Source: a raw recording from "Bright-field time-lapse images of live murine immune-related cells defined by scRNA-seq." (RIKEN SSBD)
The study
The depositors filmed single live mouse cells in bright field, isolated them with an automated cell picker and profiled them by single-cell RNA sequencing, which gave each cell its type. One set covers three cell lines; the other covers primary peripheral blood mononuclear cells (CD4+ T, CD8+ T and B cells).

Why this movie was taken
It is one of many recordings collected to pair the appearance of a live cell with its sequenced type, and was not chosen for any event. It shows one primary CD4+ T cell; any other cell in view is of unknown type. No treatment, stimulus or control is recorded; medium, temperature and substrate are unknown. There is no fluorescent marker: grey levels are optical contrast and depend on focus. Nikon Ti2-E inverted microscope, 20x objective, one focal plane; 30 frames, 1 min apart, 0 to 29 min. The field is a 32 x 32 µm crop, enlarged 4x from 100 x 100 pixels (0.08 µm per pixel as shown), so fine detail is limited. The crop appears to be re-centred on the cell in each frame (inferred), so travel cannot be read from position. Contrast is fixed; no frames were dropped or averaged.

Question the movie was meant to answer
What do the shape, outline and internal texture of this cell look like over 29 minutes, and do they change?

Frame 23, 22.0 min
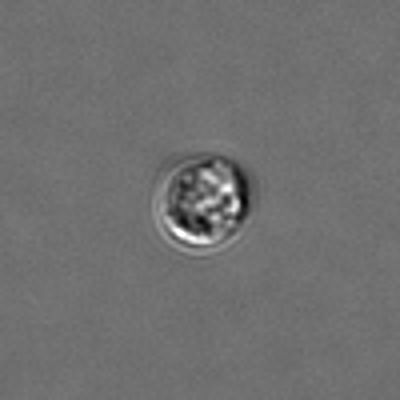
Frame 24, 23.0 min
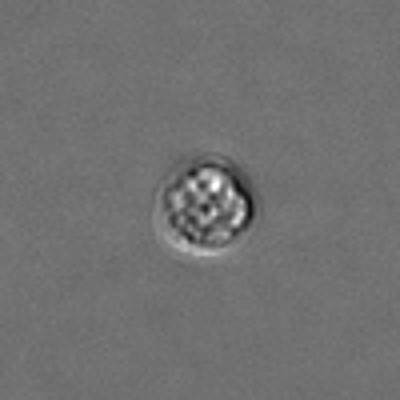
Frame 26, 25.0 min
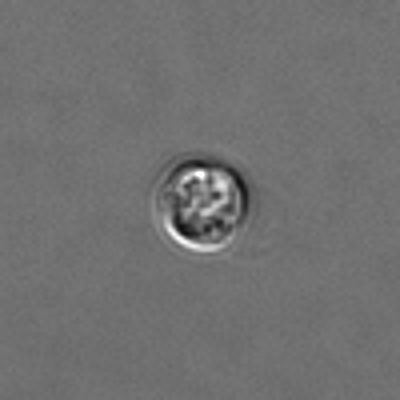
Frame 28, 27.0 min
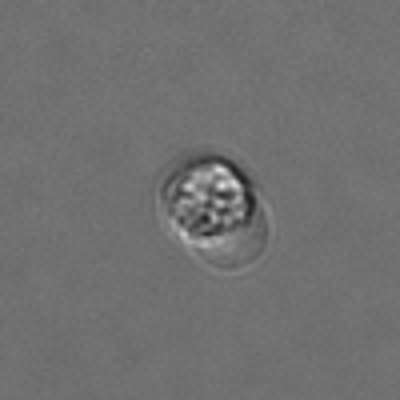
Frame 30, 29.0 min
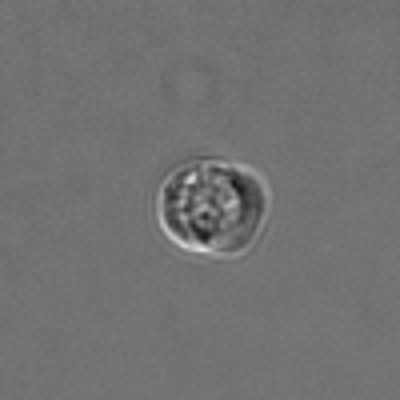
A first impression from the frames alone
The dome stays almost as clear as medium for minutes, although a compartment open to the cytosol should mix in seconds. Seen: the dome is barely visible at 24 and 25 min, nearly matches the medium at 26, is slightly darker at 27, has granular material at its base at 28 and is a darker, textured crescent at 29. Established: soluble proteins diffuse a few micrometres in about a second or so, and ordinary blebs fill with cytosol. Inference: if this is a bleb, its low contrast for at least two to three minutes suggests a barrier at the neck (dense cortex, or a nucleus plugging it), leakage through a permeable bleb membrane, or strong local water entry. The later gain in contrast could be the barrier opening, water leaving or cortex rebuilding. Bright-field contrast depends on focus, and focus changes between these frames, so the trend is suggestive only.

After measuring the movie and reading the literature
Clear dome is probably a stitching double image
The nearly transparent bulge beside this one T cell is most likely a faint second picture of the cell, blended in where two overlapping camera fields were joined, so its clearness cannot be read as what a bleb contains; the raw fields needed to prove this were not available.

A pale, rounded disc appears beside this one T cell in 6 of 30 frames and gains contrast unevenly. Real blebs are filled by flowing cytoplasm, at least in zebrafish germ cells, so one that stays clear for minutes would be notable; compartmentalised blebs are known elsewhere.

The decisive test, looking at the raw camera fields, cannot be run here. What can be seen points away from a bleb. The disc is about 7 um wide, nearly as wide as the cell, changes position, and arrives without the body losing area. Empty medium far from the cell changes too: pixel noise, stable for 23 frames, falls as a top-to-bottom gradient to 0.73 of normal at the bottom edge. A cell protrusion cannot do that; averaging two exposures can, equal weights giving 0.71. Similar moving gradients occur in 2 of 5 other movies. Graded blending of overlapping fields is standard. That it was used here is inferred, since the record is silent.

A cell in an overlap is recorded twice. If it drifted, or the fields were misaligned, the mosaic shows a second, fainter picture. Its weight, estimated in the disc's rows from background alone, is about zero in frames 23-24, then 0.07, 0.03, 0.10, 0.15, 0.15 and 0.23 in frames 25-30; only frame 26, where the disc is faintest, has an interval reaching zero. Disc contrast follows this, though with six points, hand-started circles and a shared time trend. Scaled to full weight, the disc would have the contrast of a whole cell to within an order of magnitude.

Several results went the other way. Within single frames the disc's rim should be stronger lower down: it is in frames 25 and 26, not in 28, and the reverse holds in 27 and 29. The disc's texture matches the body no better than unrelated frames do, and autocorrelation gave no second peak. Of the 2 other movies with a noise gradient, plate2_13 shows a ghost outline by eye, but an automatic score misses significance there (p = 0.14); plate4_16 shows none and its score goes the opposite way. Raster timing could explain that, untested. Three flat-noise movies show no ghost.

I therefore put a double image at about 85%. Pixel averaging in the depositors' processing could have produced the finding, so neither the clearness nor the later darkening supports a diffusion barrier, leak or water entry. A real blister coinciding with seam entry is not excluded. Other clear bulges in this dataset should first be checked for a background noise gradient.

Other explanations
1. Real cytosol-poor bleb or blister coinciding with seam entry (about 7%). For: smooth attached outline; rim not following w within frames 27 and 29; no texture match. Against: cell-sized disc, unchanged body area, changing position, onset together with the noise gradient.
2. Ordinary cytosol-filled bleb or lamella of low contrast through focus (about 4%). For: bright-field level depends on focus. Against: as above.
3. Neighbouring ghost cell or vesicle, truly there or from the other tile only (about 4%). For: round, cell-sized, no texture match. Against: needs coincidence with the noise change unless it too is blended in.
4. Noise fall from illumination or encoding unrelated to the disc. Against: the background median moves only 112.3 to 114.2 and the noise change is spatial and moves through the crop in 3 of 6 movies.
5. Motion within one exposure. Against: would not lower background shot noise (inference).

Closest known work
Nearest opened: PMC5504007 (MIST; passages). Same: overlapping tiles in time-lapse, linear or non-linear blending when composing the mosaic. Differs: the passages read do not describe ghost cells or this dataset. Nothing is left as new biology; what remains is a caution for this dataset.
PMC6391022 (opened, passages): zebrafish germ-cell blebs inflate with cytoplasm at constant cell volume; real blebs, other cell.
PMC13083957 (opened, passages): calcium and some proteins compartmentalised in expanding blebs, with water influx; nearest to the first reader's idea, in DLD1 cells.
PMC3206950 (opened, passages): large cytoplasmic blebs within minutes of serum, COLO 320DM cells.
PMC4732040 (not opened; abstract): seam choice to avoid ghosting of moving foregrounds in video stitching.

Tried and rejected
Autocorrelation for a displaced copy: no decisive peak. Automated ring search: locked on to the body halo in most frames; replaced by hand-started circles. The w model in a check is ill-determined in frames without a gradient. Body texture falls from 38.7 +- 5.3 to 30.0 in frames 28-30, as 1-w predicts, but frames 2, 9 and 17 reach 28-31 anyway. Simulation used another movie's cell and is illustrative. Within-disc brightness gradient: mixed to adverse. Texture match: null. Automatic contrast against noise: significant in the expected direction in 1 of 2 movies with a ghost, none of the 3 flat ones, opposite in plate4_16.

